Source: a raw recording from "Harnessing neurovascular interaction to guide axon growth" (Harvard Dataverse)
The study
The authors grow microvessels from human brain endothelial cells (hCMEC/D3, unlabelled) and GFP-labelled human brain pericytes in a collagen/hyaluronan gel inside a microfluidic device, and test, among other things, how well the vessel walls act as a barrier. No neurons are described in this assay.

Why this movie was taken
It is one of several stage positions filmed in the barrier assay, in which 4-kDa FITC-dextran is perfused through the gel, outside the vessels, with or without thrombin (used to disrupt the barrier). This file is read as static culture (grown without flow), with no thrombin named; day 5 per the paper. Grey is 488 nm fluorescence: GFP cells and dextran share this one channel, and regions that exclude dye look dark. Single confocal plane, 59 frames, 61.1 s apart, 0 to 59.0 min; 0.82 µm/pixel (field about 630 µm). Time 0 is frame 1; the start of perfusion and the pump rate are unrecorded. Contrast is fixed (gamma 0.7), and brightness is not comparable between movies. Images are smoothed and not registered, so drift can move cells or take them out of the plane. An abrupt view change at frame 28 is an inferred sample or focus shift. The field need not contain a lumen.

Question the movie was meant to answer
How does dextran fluorescence change over time in the gel and, if any are in view, inside vessel lumens?

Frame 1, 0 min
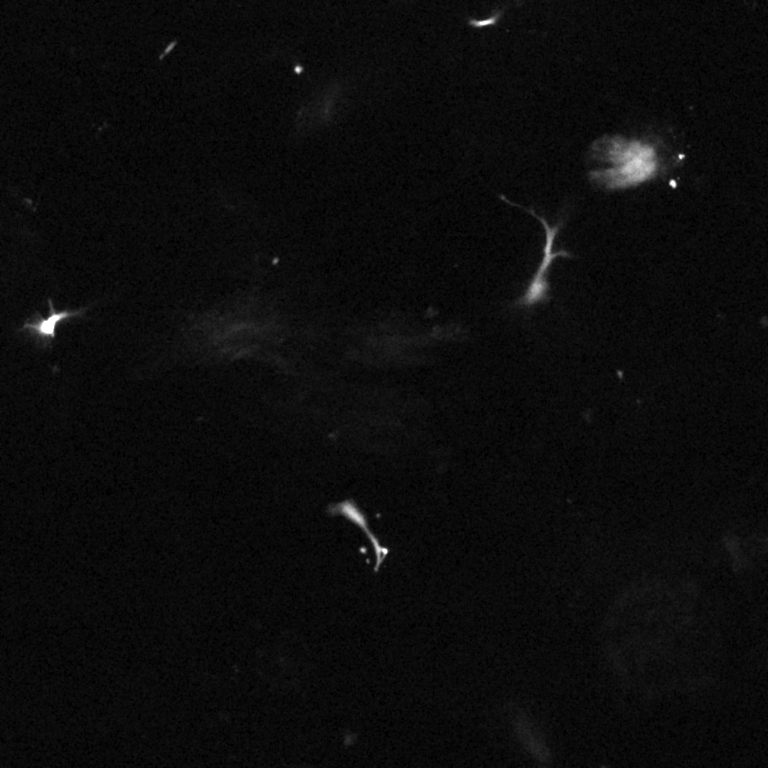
Human brain endothelial cells have been given five days in a soft collagen/hyaluronan gel to build microvessels, with brain pericytes beside them. In brain capillaries, endothelial cells seal their borders with tight junctions and restrict small solutes, while pericytes lie along the outer wall and help stabilise it. The assay tests that seal from the outside in: 4-kDa FITC-dextran, small enough to diffuse readily through hydrogel, is perfused through the matrix. An intact, closed lumen should stay darker than the gel around it, while a leaky or open one should fill. These vessels grew without flow, so their endothelium lacked sustained shear, a cue known to promote barrier maturation.

At this moment the gel is nearly black, so little detectable dextran has reached this plane. The discrete bright cells are therefore most likely GFP pericytes. One extends a long, branched process from its cell body, another is compact with short spikes, and a third is broad with a streaked interior, probably spread on a surface. Small round bodies beside some cells may be debris or blebs. The faint bands across mid-field are probably out-of-plane pericytes, possibly along a vessel. The endothelium is unlabelled, so without surrounding dye no lumen can be identified or excluded, and barrier function cannot yet be read.

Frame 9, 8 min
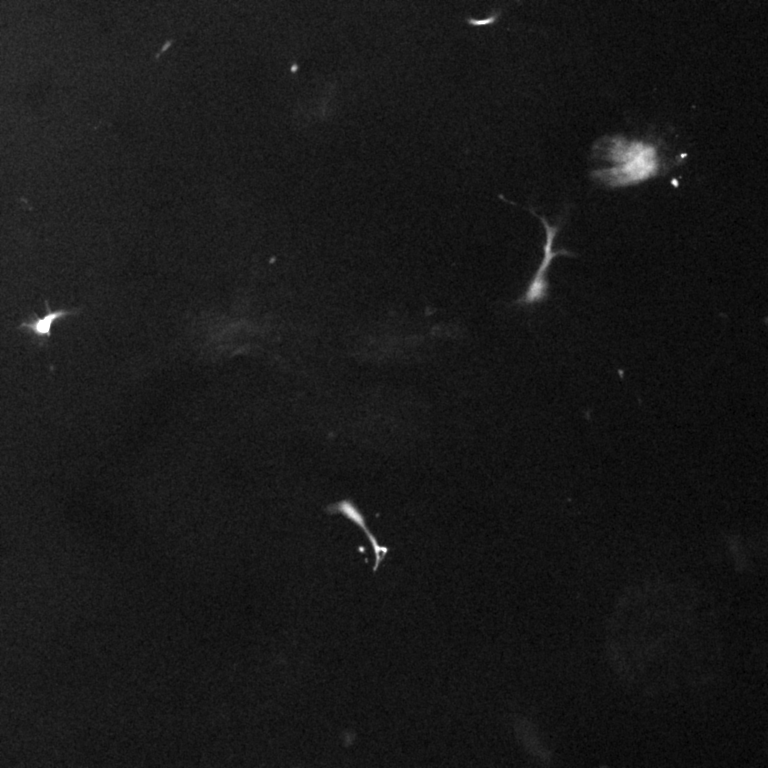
The dextran is now reaching this plane, and the gel is starting to load from one side. The matrix around the compact, spiky pericyte brightens gradually from about 3 to 4 min, while the gel beyond the branched pericyte lags, leaving a shallow gradient across the field. For 4-kDa dextran, with a diffusivity in soft gel of probably around 100 µm²/s, diffusion would cover a few hundred micrometres in 8 min. The slow, smooth rise therefore fits diffusion from a source on that side, perhaps helped by slow interstitial flow.

A faintly darker band has begun to show between the spiky pericyte and the elongated one, below the hazy mid-field cells. It could be a vessel keeping dye out, but a denser patch of gel or uneven dye arrival would look similar, so barrier function remains unread. The pericytes keep their shapes and processes apart from slight drift, with no sign of contraction or retraction as dye arrives.

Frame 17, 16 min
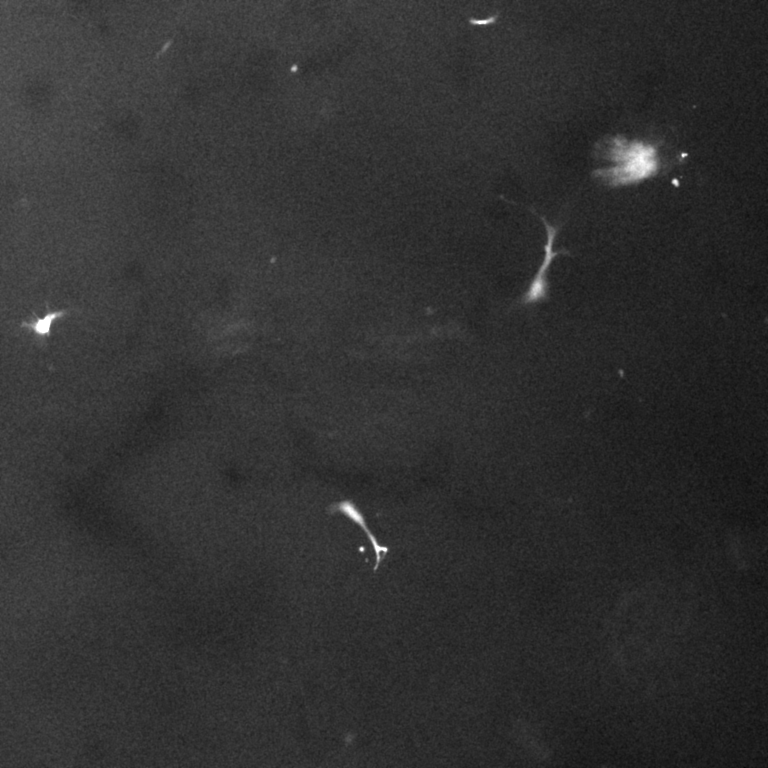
Dextran keeps loading the gel on both sides. The matrix beyond the branched pericyte, which took up its first traces before 8 min, now holds roughly a third of the signal beside the spiky pericyte, up from about a fifth. The rise is smooth with no sharp front, which still fits diffusion from that side, possibly with slow flow.

The loaded gel now outlines structures that take up less dye. The faint band below the hazy mid-field cells has become a bent track, roughly 35-40 µm wide, that holds its position. Its signal stays about a third below the neighbouring gel, from 8 to 16 min, while that gel brightens more than threefold. A lag in dye arrival would have narrowed that proportional gap, so dye exclusion is the better reading. This favours an unlabelled endothelial tube or cord, though no wall is resolved and dense gel remains possible. Smaller dark spots, and a patch above the elongated pericyte, could be single endothelial cells or vessel cross-sections.

The band brightens in step with the gel, as out-of-focus dye would make it do; it shows no extra filling of its own, but permeability is still unread. The pericyte bodies hold their shape; their thinnest processes fade, probably because the brighter gel masks them.

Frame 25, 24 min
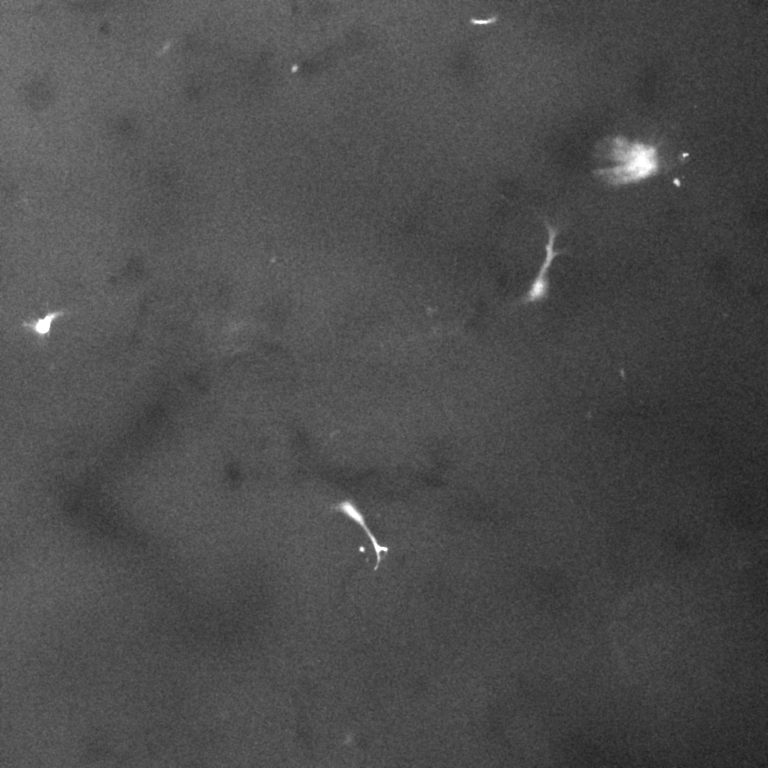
Dextran continues to load the gel smoothly, and the far side beyond the branched pericyte is catching up: it now holds somewhat under half the signal of the near side, up from about a third. The gradient is shrinking, but the matrix has not equilibrated with its source. As the surrounding concentration rises, unlabelled structures stand out by exclusion. Dark spots roughly 10-25 µm across now dot the gel, a size that fits single or clustered endothelial cells, whose membranes keep dextran out.

The patch above the elongated pericyte now looks less like a single cell or cross-section: it resolves into a knobbly strand over 100 µm long, probably endothelial cells joined in a cord or narrow tube. The broader bent track stays put with soft edges, as a vessel partly outside the focal plane would. Neither shows a distinct lumen, and solid cells exclude dye as well as sealed vessels do, so darkness alone does not demonstrate a barrier.

The pericyte bodies remain in place. The branched cell's finest process is almost lost against the bright gel but can still be traced along its original path, ending beside small dye-excluding bodies. It has been masked, perhaps with slight focus drift, rather than withdrawn.

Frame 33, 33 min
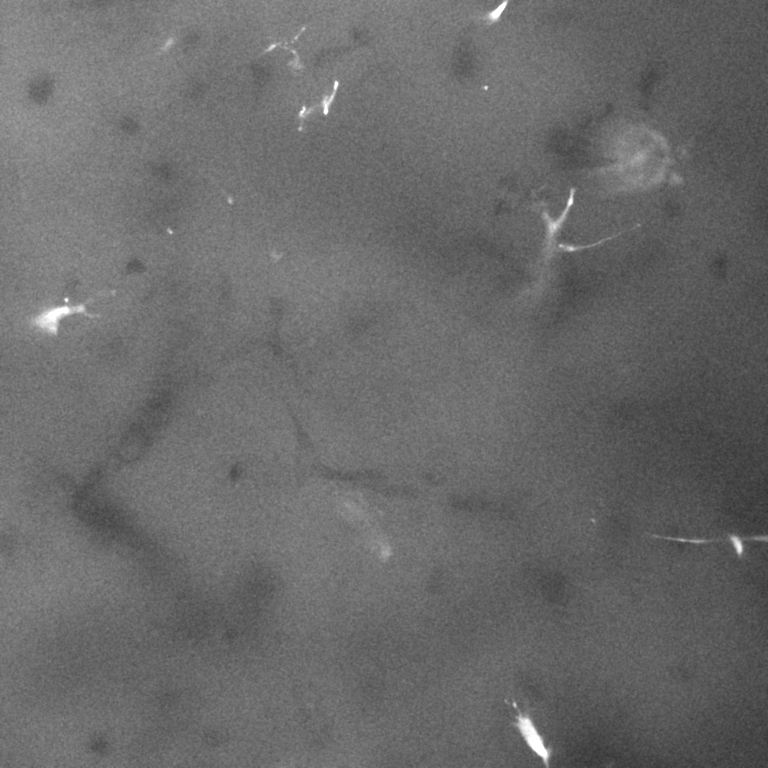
The pericytes did not sprout these arms in a minute: between about 26.5 and 27.5 min the view jumped to a different plane, and every cell changed at once. The new plane samples other parts of the same cells. The branched pericyte shows a fork and a slender side process about 70 µm long while its body blurs. The spiky pericyte shows two fine forked tips that blur again by 33 min as other pericytes sharpen, so the focus is still settling. Newly seen pericytes were probably outside the earlier plane.

The endothelium now looks more network-like. The knobbly strand appears as part of a thin, bent, partly interrupted dark line, roughly 10 µm wide and about 300 µm long, probably a cord of joined cells or a narrow vessel. The wider track is sharper, with a paler patch in one arm that could be lumen or merely gel between cells. A second, blurrier branching shape that excludes dye passes behind the branched pericyte, with its darkest part at the cell's foot, so this pericyte may lie on an endothelial branch point.

After the jump the gel brightens at least as fast as before and the far side still lags, so dextran is loading at full pace. The jump itself added only a small brightness step. The tracks persist and leakage remains unread.

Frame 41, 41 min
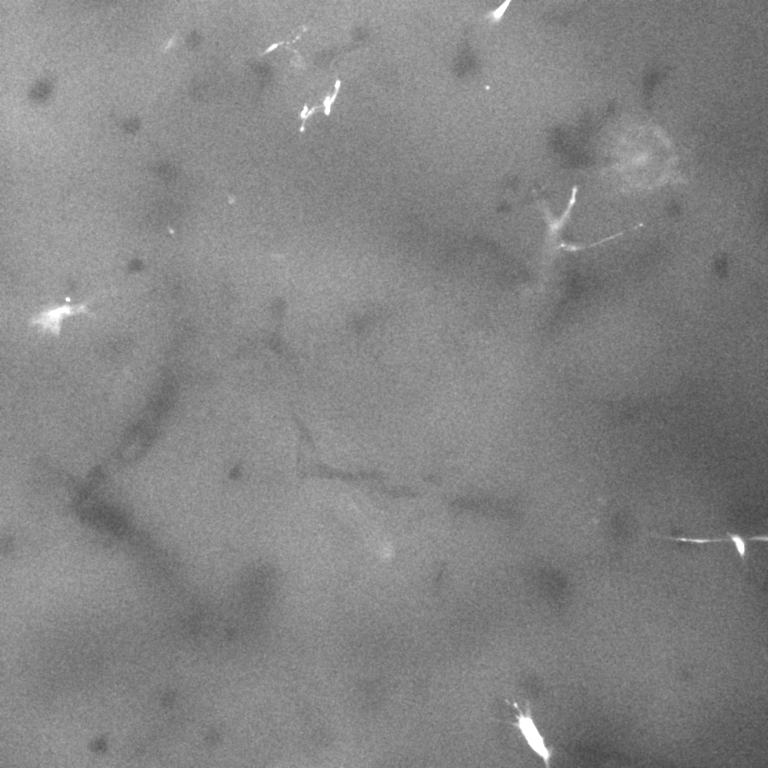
Dextran is still accumulating in the gel. Over these eight minutes the near matrix brightens by about a third and the far side by about half, within one view, so this rise is not a product of the earlier jump. The side beyond the branched pericyte is catching up but remains darker, so the gel has not equilibrated after 41 min, perhaps because the source concentration is itself still rising.

The wide track stays darker than its surroundings by the same proportion as they load, as sealed vessels or solid cell cords would. The pale patch in its upper arm, roughly 15-20 µm across, persists with a dark rim and brightens about in step with the gel. It could be a lumen already open to dye or a gel pocket between endothelial cells; it shows no separate filling step that would mark a new leak.

The narrow cord keeps a small fork at its bend, probably two endothelial strands meeting. Its upper stretch is so faint that it comes and goes against the noise, with no real loss. The spiky pericyte blurs as the lowest pericyte's fine spikes sharpen, so slow focus drift explains these changes better than remodelling.

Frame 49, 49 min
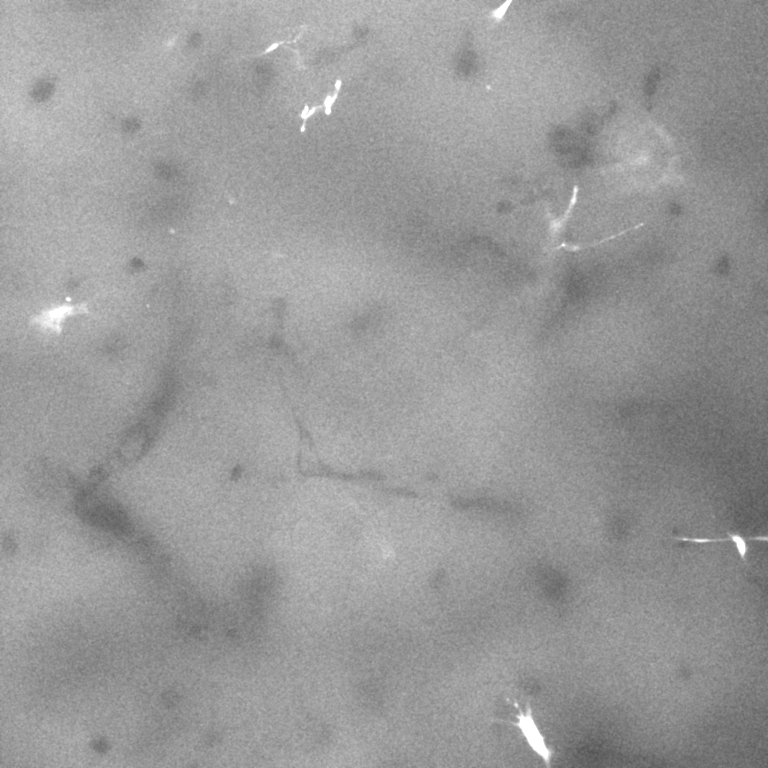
Dextran continues to load the gel, a little more slowly on the near side, and the side beyond the branched pericyte keeps closing the gap, now at about two thirds of the near side's signal. Against the brighter matrix, the endothelial network reads more clearly. The narrow cord's upper stretch is a fine line running from the bend to a small rounded body above it, probably a thin endothelial process reaching a neighbouring cell; it has stayed in place, so the cord is not regressing.

At the bend, two strands only about 3-5 µm thick enclose a pale, narrow triangle. They are too thin for cell bodies, so they are probably endothelial processes bridging cells, with gel between them, though a small dye-filled lumen would look similar.

The wide track remains darker than its surroundings, so part of it still excludes dye. The pale patch in its upper arm shows no separate jump in brightness, so it gives no sign of a new leak. The branching, dye-excluding shape behind the branched pericyte now stands out too, with arms spreading to either side of that cell's foot. Beside the broad, hazy pericyte, the dark patch now resolves into several rounded bodies, probably clustered endothelial cells. The pericytes stay in place, without obvious contraction.

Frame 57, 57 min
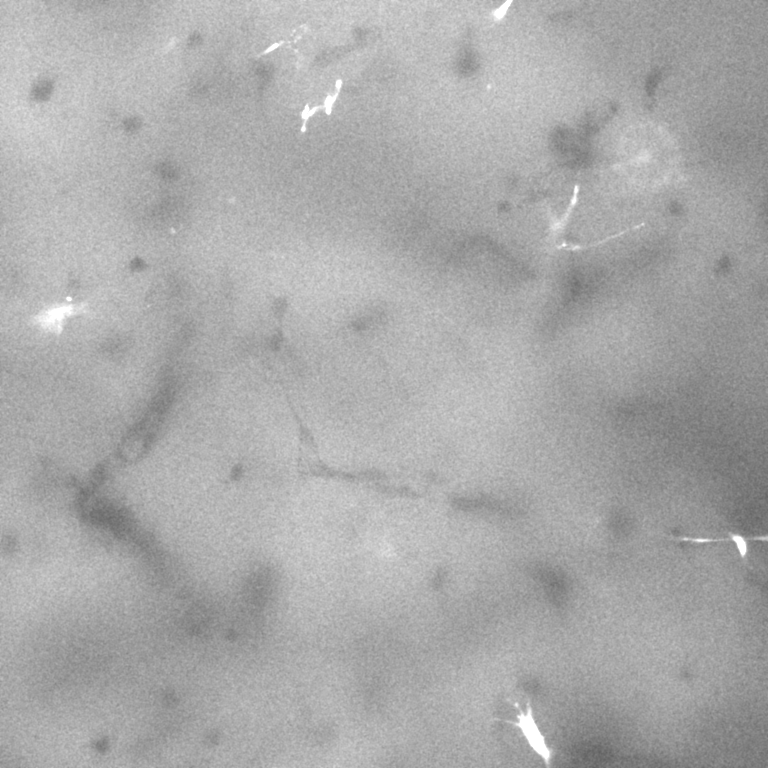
After nearly an hour, the gel is still taking up dextran, by roughly an eighth in the near matrix and a fifth beyond the branched pericyte since 49 min, so the far side is still behind but gaining. The endothelial tracks remain darker than the gel. In open gel, 4-kDa dextran should diffuse across 30-40 µm in probably about 10 s, so slow arrival cannot explain this lasting deficit. Membranes are most likely excluding dye, either as a sealed wall or as solid cell bodies. Single rounded cells in the gel show a similar deficit of about a third, so the track need not contain a hollow at all.

The pale pocket in the wide track's upper arm now reads as a rounded, dark-rimmed space about 15 µm across, at roughly 85-90% of the gel's brightness. That suggests a lumen open to dye or gel enclosed by cells, although out-of-focus dye adds to its signal. It shows no abrupt filling, so there is no sign of a new leak.

The small pericyte near the spiky one keeps the dotted process it has shown since it came into view, so the dots are not fresh beading; its blurred side branch has faded, as a part slipping out of the plane would. The other pericytes keep their positions.

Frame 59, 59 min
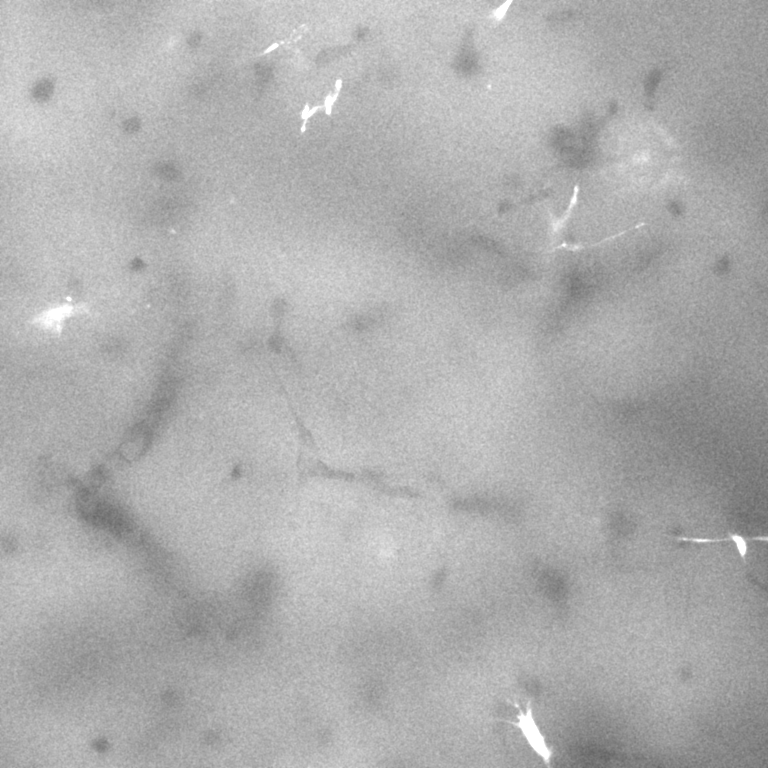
Nothing in the tissue visibly changed over these last two minutes, but dextran uptake goes on: the near gel gains about 2% and the far side about 5%, continuing the same steady climb. The side beyond the branched pericyte is still darker, at about 70% of the near side. Much of the early difference has evened out within the hour; a still-rising source, loss of dye on that side, or shading by cells out of the plane probably maintains the rest.

The wide endothelial track still holds less dye than the gel, and its pale, dark-rimmed pocket shows no sudden filling. The sharper lower arm of the track has kept the same proportion of the gel's brightness since 33 min. If it were a closed lumen filling with a half-time of up to about two hours, that proportion should have risen measurably, so steady leakage at that rate is unlikely there. Slower leakage, or dye draining as fast as it enters, cannot be excluded. The narrow cord's upper strand flickers at the edge of visibility but stays in place, and the pericytes show no obvious contraction.

The movie therefore shows lasting dye exclusion, but without a clearly resolved lumen it cannot separate a tight barrier from a solid cord of cells.

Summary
Brain endothelial cells build cords and tubes in the gel, and their membranes and junctions should restrict dextran supplied from outside. At 0 min the gel was nearly dark and only GFP cells, most likely pericytes, stood out. Dextran became evident around the spiky pericyte from about 2 to 4 min and reached the far side, faintly, before 8 min. This smooth, graded rise fits diffusion, perhaps with slow flow. As the gel loaded, unlabelled endothelial structures appeared by excluding dye: a bent track about 35-40 µm wide by 16 min and a knobbly strand by 24 min. A view change between about 26.5 and 27.5 min exposed another plane, where a narrow cord joined that strand at 33 min with thin processes at its bend, and a second branching track passed behind the branched pericyte. Loading was fastest just after 30 min, eased by about a quarter, and had not stopped or evened out by 59 min. The tracks stayed darker than the gel, and the pericytes held position without obvious contraction. Apparent changes in their processes fit focus and masking better than remodelling.

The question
Partly. The gel's course is clear: nearly dark at 0 min, graded at 16 min, then steadily brighter from 33 through 49 to 59 min. The far side rose from about a fifth of the near side's signal at 8 min to about 70% at 59 min. The view change added only a small step, roughly 5%, so the direction and pace carry across it, though exact values do not. The lumen half is only narrowed. The wide track sits about a third below the gel from 8 to 59 min, a proportion that hardly changes while the gel brightens many-fold. Filling with a half-time of up to about two hours should have shown in its sharper arm between 33 and 59 min, and did not. Solid cells, a sealed vessel, a very slow leak or a draining lumen remain possible; single cells show a similar deficit. Its pale pocket brightens roughly with the gel and shows no sudden filling, but it is not a confirmed lumen. Out-of-focus dye also prevents a permeability estimate.

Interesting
1. The pale pocket, about 15 µm across and dark-rimmed, keeps its place from 33 to 59 min. It could be a developing lumen open to dye, or gel enclosed by cells. My confidence in a lumen is low. A z-stack with CD31 and a polarity marker such as podocalyxin would distinguish them.

2. Pericyte placement is mixed. The branched pericyte overlies a dye-excluding branch point, and the elongated one lies close beside the knobbly strand, while most of the other sharply focused pericytes sit apart from any clear track. This may mean incomplete recruitment in static culture. Confidence is low, because one plane hides contacts above and below. In other 3D collagen cultures, endothelial PDGF-BB, PDGF-DD and endothelin-1 draw pericytes to tubes, where they promote basement membrane assembly [PMC11219904]. Three-dimensional imaging could measure pericyte-endothelial distance and basement membrane in static and flow cultures, with PDGF-BB/PDGFRβ signalling blocked or enhanced.

3. Many rounded, dye-excluding bodies sit outside the network. They are probably endothelial cells that never joined it or withdrew from it. I am moderately sure they are cells, but not which type or how healthy. Staining for CD31 and cleaved caspase-3, with live imaging from seeding, would show their identity, survival and history.

